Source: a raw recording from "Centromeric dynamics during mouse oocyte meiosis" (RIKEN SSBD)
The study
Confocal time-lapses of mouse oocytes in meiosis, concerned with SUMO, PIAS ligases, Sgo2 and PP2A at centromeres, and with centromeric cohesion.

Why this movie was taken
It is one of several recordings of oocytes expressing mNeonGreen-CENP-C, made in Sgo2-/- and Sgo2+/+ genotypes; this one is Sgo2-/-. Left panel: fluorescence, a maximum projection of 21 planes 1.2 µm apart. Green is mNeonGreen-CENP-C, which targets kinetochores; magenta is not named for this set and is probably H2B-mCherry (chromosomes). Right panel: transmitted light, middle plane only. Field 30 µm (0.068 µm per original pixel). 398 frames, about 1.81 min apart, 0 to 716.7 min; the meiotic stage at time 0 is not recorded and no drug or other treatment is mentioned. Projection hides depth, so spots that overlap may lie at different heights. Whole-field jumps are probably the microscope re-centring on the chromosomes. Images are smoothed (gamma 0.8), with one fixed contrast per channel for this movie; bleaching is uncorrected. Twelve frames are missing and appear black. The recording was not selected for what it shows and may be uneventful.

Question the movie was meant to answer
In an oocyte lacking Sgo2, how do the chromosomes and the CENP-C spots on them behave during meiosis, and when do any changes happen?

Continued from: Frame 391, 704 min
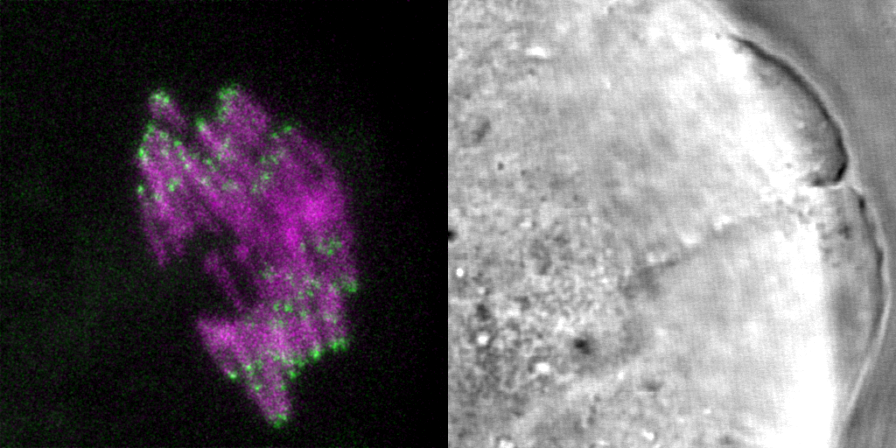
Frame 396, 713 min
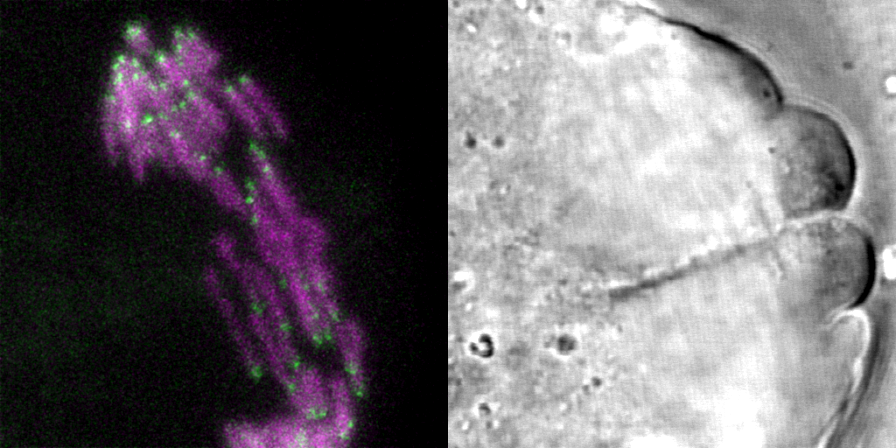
Anaphase I continues: the oocyte pulls the leading homologue sets from about 17–18 to 26–27 µm apart by 709 min, and one front then leaves the field. The sustained speed, roughly 1.5 µm/min, suggests spindle elongation contributes as well as poleward pull.

Several chromosomes lag between these sets, drawn into parallel bars along the spindle with CENP-C at the ends facing one pole and arms trailing behind. By 713 min some free arm ends show that these chromosomes have come loose from their partners. Some bars are thin and carry one CENP-C spot each, including two that run side by side with their spots about 1 µm apart, as lone sister chromatids would. So sister centromeres have probably come apart in at least some chromosomes, as expected without Sgo2, although neighbouring bars could come from different chromosomes. Denser midzone chromatin has CENP-C toward both poles, so some homologues may still be joined, or may simply overlap. Late resolution or faulty attachments, perhaps of single chromatids, could cause lagging; Sgo2 loss cannot be blamed from this oocyte alone.

The cortex forms rounded lobes flanking the notch, with extra indentations by 713 min, probably from actomyosin contraction. The dark line sharpens but still spans mainly the granule-free spindle, favouring central-spindle midzone over membrane. The spindle lies nearly parallel to this cortex, and no polar body has been cut off.

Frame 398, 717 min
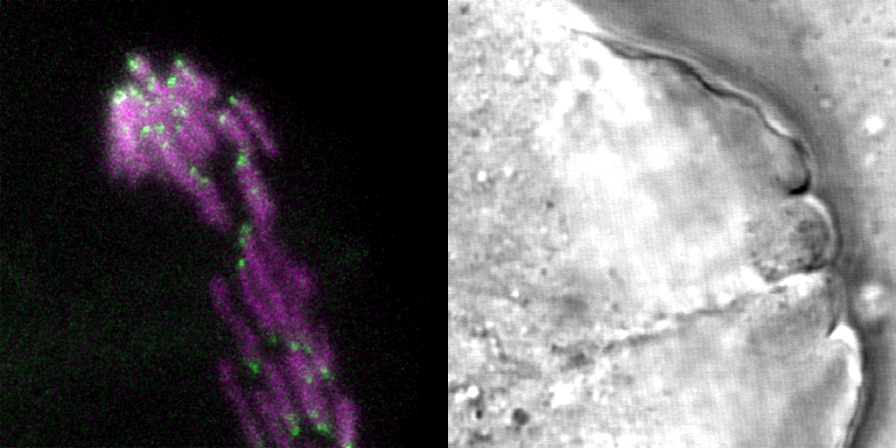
The oocyte is still in anaphase I as the recording ends, with several chromosomes still lagging. Poleward movement has slowed: the visible leading set moves only from about 17 to 18 µm from the midzone line, roughly 0.3 µm/min, and becomes more compact. The lagging chromosomes facing the other pole move at least 2 µm farther from this set. A laggard near the visible set draws poleward, narrowing the midzone bridge to a thin neck, so trailing arms are probably still sliding past one another or resolving. Unresolved homologues remain possible.

The cortical lobes shrink, wrinkle and give way to a smaller one beside them, suggesting bleb-like bulges retracting under actomyosin contraction, although changed focus may contribute. The midzone line becomes beaded, but no polar body separates.

Without Sgo2, bivalents nevertheless aligned and began separating at about 697 min. The two thin bars beside the visible set still carry one CENP-C spot each, now about 1.4 µm apart, so they are probably single chromatids, though sister identity is not proved. The recording ends before metaphase II, when loss of centromeric protection should be clearest.

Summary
In meiosis I, arm cohesin and crossovers tether homologues while kinetochores pull them toward opposite poles; separase then cuts arm cohesin. In other work, Sgo2 recruits PP2A to protect centromeric cohesin, keeping sisters together, and also helps bi-orientation, limits bivalent stretching and silences the spindle checkpoint (PMC3816256).

This Sgo2-/- oocyte began with loosely arranged bivalents (0–211 min), which drew together from about 226 min into a plate by 271 min, as the presumed poles moved from 26 to about 30 µm apart. It then stayed in metaphase I for about 425 min, with repeated loosening and tightening. Individual bivalents sent CENP-C-tipped arms toward the poles, first at 244 min and most persistently from about 439 min. The poles stayed about 30 µm apart, and much of the plate's turning (271–444 min) was probably the oocyte rolling.

Anaphase I began at about 695–699 min, so separase had probably acted. The CENP-C fronts moved from 10 to 17 µm apart by 704 min and 26–27 µm by 709 min, while several chromosomes lagged. Resolved CENP-C spots nearly doubled, from about 35 to 70, and dimmed, so sister kinetochores probably came apart. The cortex folded and formed lobes, but no polar body had separated by 717 min.

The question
The movie answers it largely up to anaphase I. Without Sgo2, bivalents formed a plate (271 min), oscillated unevenly (for example 354, 516 and 679 min) and kept homologues joined until anaphase I (699–717 min). Close CENP-C pairs shared a pole-facing end at 354 min and moved in common groups during anaphase, suggesting that sister co-orientation was largely retained. From 697 min, sister kinetochores probably separated: spot number nearly doubled by 704 min, and thin lagging bars with one spot each look like single chromatids (713–717 min). In one Sgo2+/+ oocyte of the study the count rose only from about 40 to 50 and sisters stayed as tight pairs; another Sgo2-/- oocyte behaved like this one and later showed scattered units that look like single chromatids.

The movie ends before metaphase II, and projection leaves sister identity unproved. The starting stage is unknown and timing varies: of two other Sgo2-/- oocytes, one began anaphase at about 168 min with cleaner separation and one had not begun by 717 min. Neither the long metaphase nor the lagging can therefore be attributed firmly to Sgo2 loss.

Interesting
1. Bivalents extend arms of 2–4.5 µm, often on one face only, then retract. This could reflect unequal microtubule pulling or poor error correction, possibly through lost MCAK recruitment. The excursions are clear; their cause is a guess. Track kinetochores in 3D in both genotypes, label cold-stable microtubules and restore MCAK at centromeres.

2. Anaphase starts after a long metaphase although arms still projected shortly before (679–695 min), and several chromosomes then lag. Poor checkpoint silencing without Sgo2 could prolong metaphase; slow arm resolution or faulty attachment of single chromatids could cause lagging. Lagging is certain; the links are weak. Image Mad2 and a separase sensor, and test topoisomerase II activity.

3. The spindle elongates nearly parallel to the nearby cortex, which forms lobes while a beaded line develops across the midzone. Polar body extrusion might be misplaced or fail, or the spindle may still rotate. The geometry is fairly clear; the outcome is unknown. Record longer with membrane, actin and microtubule markers, including controls for imaging damage.

